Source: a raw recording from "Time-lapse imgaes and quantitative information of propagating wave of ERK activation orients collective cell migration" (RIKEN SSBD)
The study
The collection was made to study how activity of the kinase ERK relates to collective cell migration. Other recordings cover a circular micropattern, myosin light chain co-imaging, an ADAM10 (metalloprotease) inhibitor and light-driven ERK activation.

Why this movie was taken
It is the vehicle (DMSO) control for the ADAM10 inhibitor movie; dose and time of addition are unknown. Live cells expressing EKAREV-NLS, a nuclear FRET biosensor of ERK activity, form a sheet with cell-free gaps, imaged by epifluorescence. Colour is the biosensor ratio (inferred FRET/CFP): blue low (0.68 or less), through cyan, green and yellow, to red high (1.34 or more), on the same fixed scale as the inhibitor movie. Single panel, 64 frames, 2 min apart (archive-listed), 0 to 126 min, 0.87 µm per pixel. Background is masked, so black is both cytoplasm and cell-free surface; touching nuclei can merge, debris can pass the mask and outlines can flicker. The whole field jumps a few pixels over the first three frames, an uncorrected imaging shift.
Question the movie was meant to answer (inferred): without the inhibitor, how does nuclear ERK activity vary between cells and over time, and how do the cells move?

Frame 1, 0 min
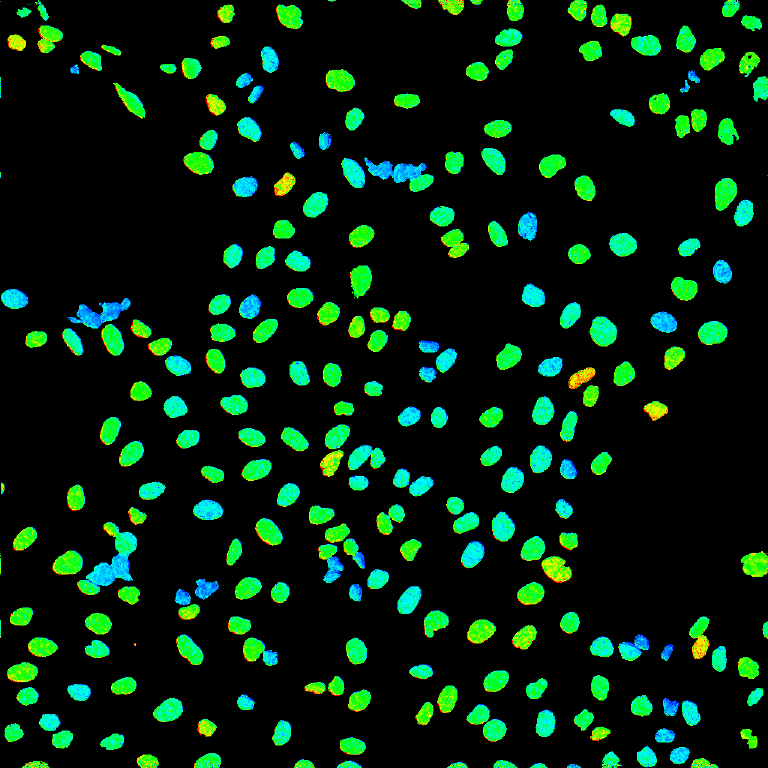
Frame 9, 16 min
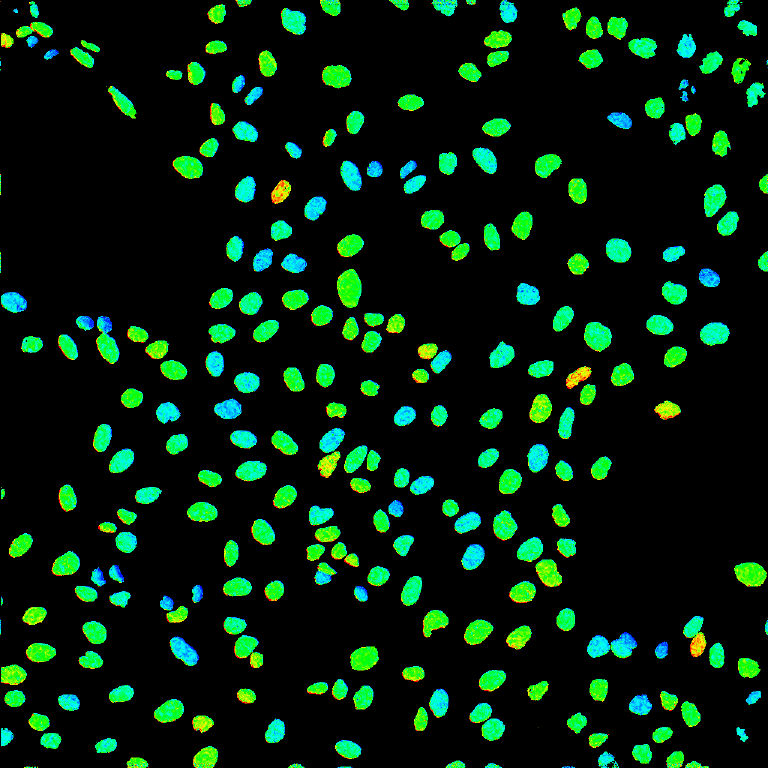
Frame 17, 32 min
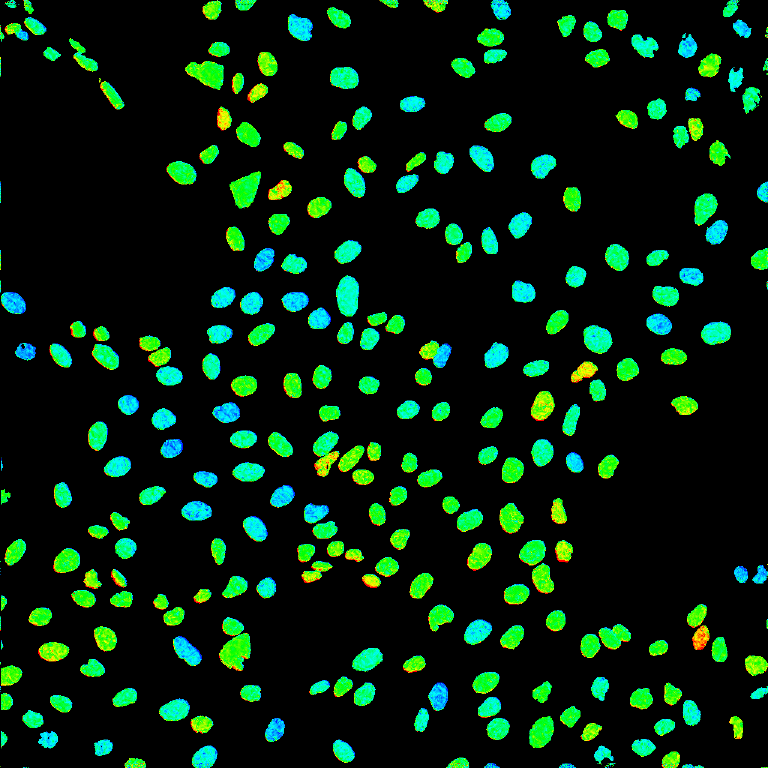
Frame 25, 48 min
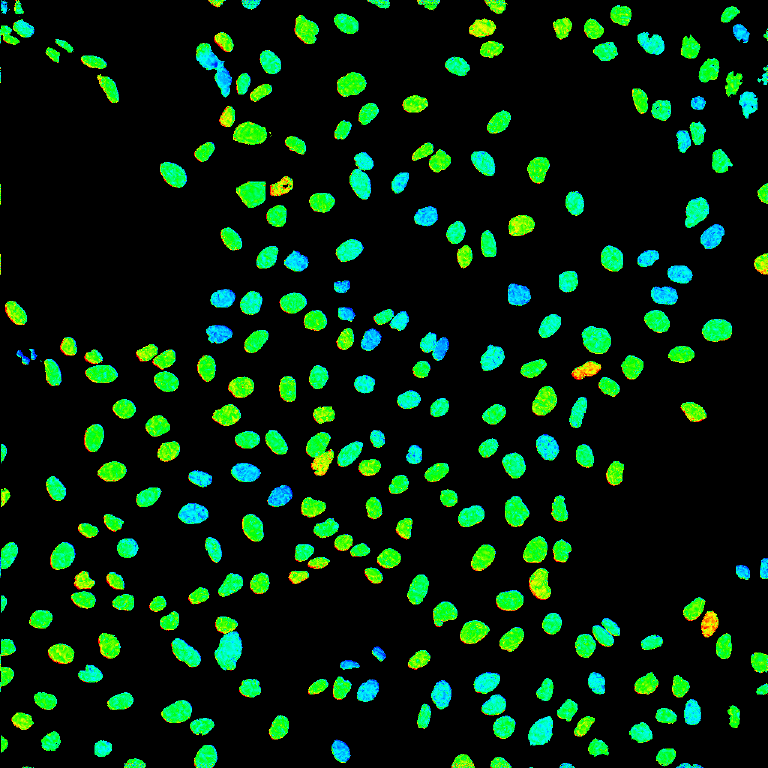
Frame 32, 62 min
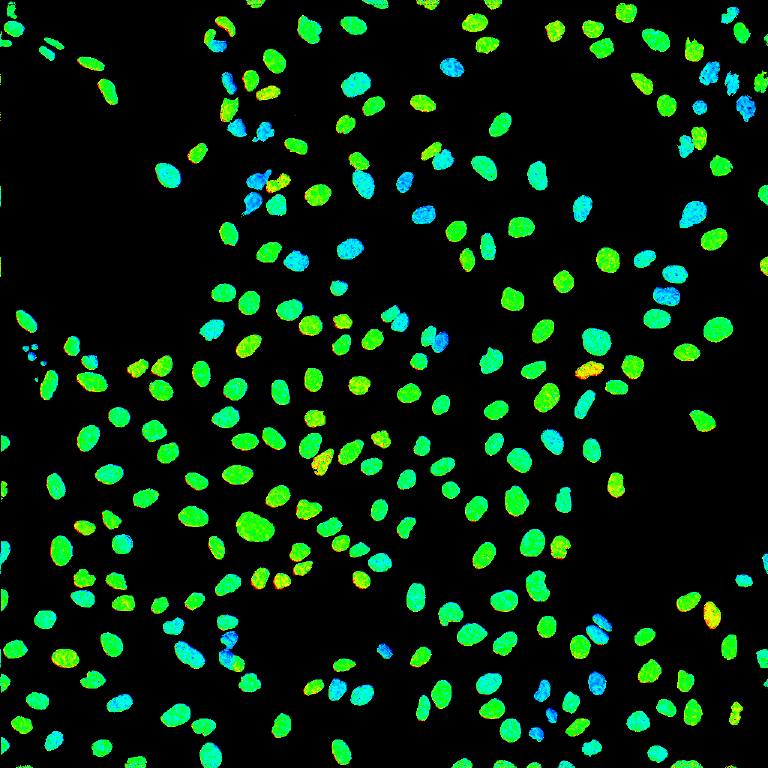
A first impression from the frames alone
Post-mitotic ERK silence varies widely in length but ends like a switch. Seen: daughters are all low at birth but leave that state at very different times. Lower-interior daughters already low at 0 min rise at about 14 to 30 min. The left-interior pair, separate by 82 to 84 min, rises at 102 and 110 min. One daughter of a pair present by 36 min below the nucleus-free oval stays low until about 74 to 78 min, then is above intermediate by 82 min, so its silence lasts about 40 min and its exit about 4 to 8 min. The right-gap pair is also still low well after 42 min. Inference: simple dilution, sensor re-import or slow kinase recovery would give graded, similar recoveries. A long variable wait with an abrupt exit suggests a threshold, such as re-established receptor access or junctions, or waiting for a neighbour's ligand pulse. The notes report unequal recovery but not this range or the all-or-none form.

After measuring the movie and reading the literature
Newborn cells stay ERK-low for twenty minutes
In two movies, all 42 newborn kidney cells that were kept and seen to switch on had read low on an ERK activity sensor for at least 22 minutes after dividing, then for a variable further time, and most switched on within about 4 minutes, much as ordinary cells do.

Two tests would decide the cause and could not be run: stimulating newborn cells at set times, and a sensor blind to CDK1. A third, whether neighbours trigger recovery, was run and is not robust. What follows is therefore about timing, in two movies of one cell line.

When these MDCK cells divide, the ratio falls at anaphase and both daughters sit near 0.80, like the quietest interphase nuclei and above the colour floor. The first reader said they stay low for very different times and return abruptly. Both hold. In DMSO 17 of 17 kept daughters (9 divisions) switched on 22 to 54 min after anaphase, median 32; in the inhibitor movie 25 of 27 (15 divisions) at 22 to 110 min. One further DMSO track gave 16 min; I dropped it for an unclear birth. Most rises took about 4 min and did not scale with the wait. The left-interior and right-gap pairs and the lower-central sisters behave as described.

The interpretation needs changing. Ordinary quiet cells rise almost as fast (4.5-4.8 min; amplitude-matched p = 0.07 and 0.33), so abruptness is no evidence of a special post-mitotic threshold. The distinctive feature is early absence of firing: 0 exits in 200 daughter-frames at 10-20 min, against 10.0 expected from nearby low cells, and likewise at two other thresholds.

How this period ends is less clear. DMSO exits at 20-30 min match expectation (5 against 4.0), but the inhibitor movie falls short (2 against 5.6), and exit rates climb with age. A fixed block and gradual recovery both fit. Nor is it shown that daughters ignore neighbours: firings near daughters under 20 min old were followed by exit in 0 of 13 cases with the inhibitor but 4 of 8 in DMSO. Of neighbour readings during silence 63% were high in DMSO and 32% with the inhibitor, over the whole wait rather than its first 20 min. Longer waits with the inhibitor, and a late pair rising as a local front arrives, suggest ligand ends the wait; drug timing is unknown.

Sensor import is complete before exit. Masking, shrinking and nuclear medians cannot create the delay, though 2 min sampling limits the rise measurement. CDK1 cross-reaction of EKAREV (PMC8548211) and lingering phosphatase could explain some of the early low reading.

Variable reactivation over 5-45 min after mitotic loss of ERK is published in zebrafish (PMC7615346). The early exit-free period and its comparison with interphase firing were not found in the papers opened; the source paper could not be read.

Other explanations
1. Gradual return of excitability, no fixed block. For: rising exit rate with age, inhibitor shortfall at 20-30 min. Against: 0 exits at 10-20 min. About 30%, not separable here.
2. Special mitotic-exit switch (receptors, junctions). For: large steps. Against: interphase rises from a similarly low baseline take a median 4.5 min (n = 67 DMSO) and 4.8 min (n = 179 inhibitor). Daughters were faster in DMSO before matching (p = 0.007); amplitude-matched p = 0.07 and 0.33, so a small difference is not excluded. Peaks were also somewhat higher in daughters (1.11 against 1.05). As sole explanation about 10%; receptors or junctions could still cause the early period.
3. Sensor artefact: CDK1 phosphorylates EKAREV (PMC8548211), so the fall at anaphase partly reflects CDK1 loss, and mitotic-exit phosphatase could hold the sensor low. About 20% that it explains much of the early period; it does not explain waits of 40-110 min.
4. Dilution or slow import of sensor: nuclei compact before exit and a ratio cancels concentration. Under 5%.
5. Mistracking, merging, mask flicker: eye checks hold. Under 5% for the delay; inhibitor divisions were mostly not eye-checked.
6. Processing: each value is a nuclear median of colour-mapped, shrunk, masked frames. This can blur neighbours and hide within-nucleus detail but has no averaging over time and cannot create a 20-50 min delay. Two-minute sampling does limit the rise to 2-4 frames, so it could hide differences in abruptness.
7. One global imaging event: DMSO exits are spread over frames 29-56. Excluded.

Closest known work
Nearest: PMC7615346 (opened, passages). Zebrafish and Drosophila embryos, modErk-KTR, 'mitotic erasure': daughters start low and reactivate with variable kinetics (5-45 min), sisters differ, recovery faster near ligand source. Same: low start, wide delay, unequal sisters, link to ligand. Differs: embryos with an FGF gradient; activity described as increasing over time; no early exit-free period (fastest about 5 min) and no comparison with interphase rises in the passages read.
What is left as new: in an MDCK sheet, the exit-free first 20 min against matched neighbours, and an exit rise much like interphase rises.
PMC8175085 (opened, passages): zebrafish endothelium, tip and stalk daughters recover unequally and progressively, greatest asymmetry about 21 min after cytokinesis.
PMC8548211 (opened, passages): same cell line and sensor, CDK1 cross-reaction; no recovery kinetics found.
PMC8918804 (opened, passages): ES cells, pulses concentrated early in the cycle; no lag found.
PMC10257726 (opened, passages): ES cells, daughters not synchronised, data not shown.
PMC9167624, PMC9613772, PMC6387119 (opened, word search): no matching measurement.

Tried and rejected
- Neighbour firing as trigger: firings in the 10 min before exit, DMSO 8 against 5.5 (p = 0.04), inhibitor 12 against 6.6 (p = 0.02) at 0.93; at 0.88 DMSO p = 0.47, inhibitor 0.01; at 0.98 p = 0.41 and 0.15. After exit, 2 of 36 neighbours (DMSO) and 12 of 72 (inhibitor, same as before exit). Not robust.
- Sister coupling: 8.5 min mean difference against 11.5 shuffled in DMSO (p = 0.12); 6.0 against 22.0 in inhibitor (p = 0.0004), confounded by shared tissue timing.
- Rise scaling with delay: none in either movie.
- Daughter rise uniquely fast: not after amplitude matching.
- ADAM10 effect on delay (p = 0.003): one movie each, dose and timing unknown, sisters treated as independent, track 310 included and two unfinished waits entered at follow-up length. Suggestive only.

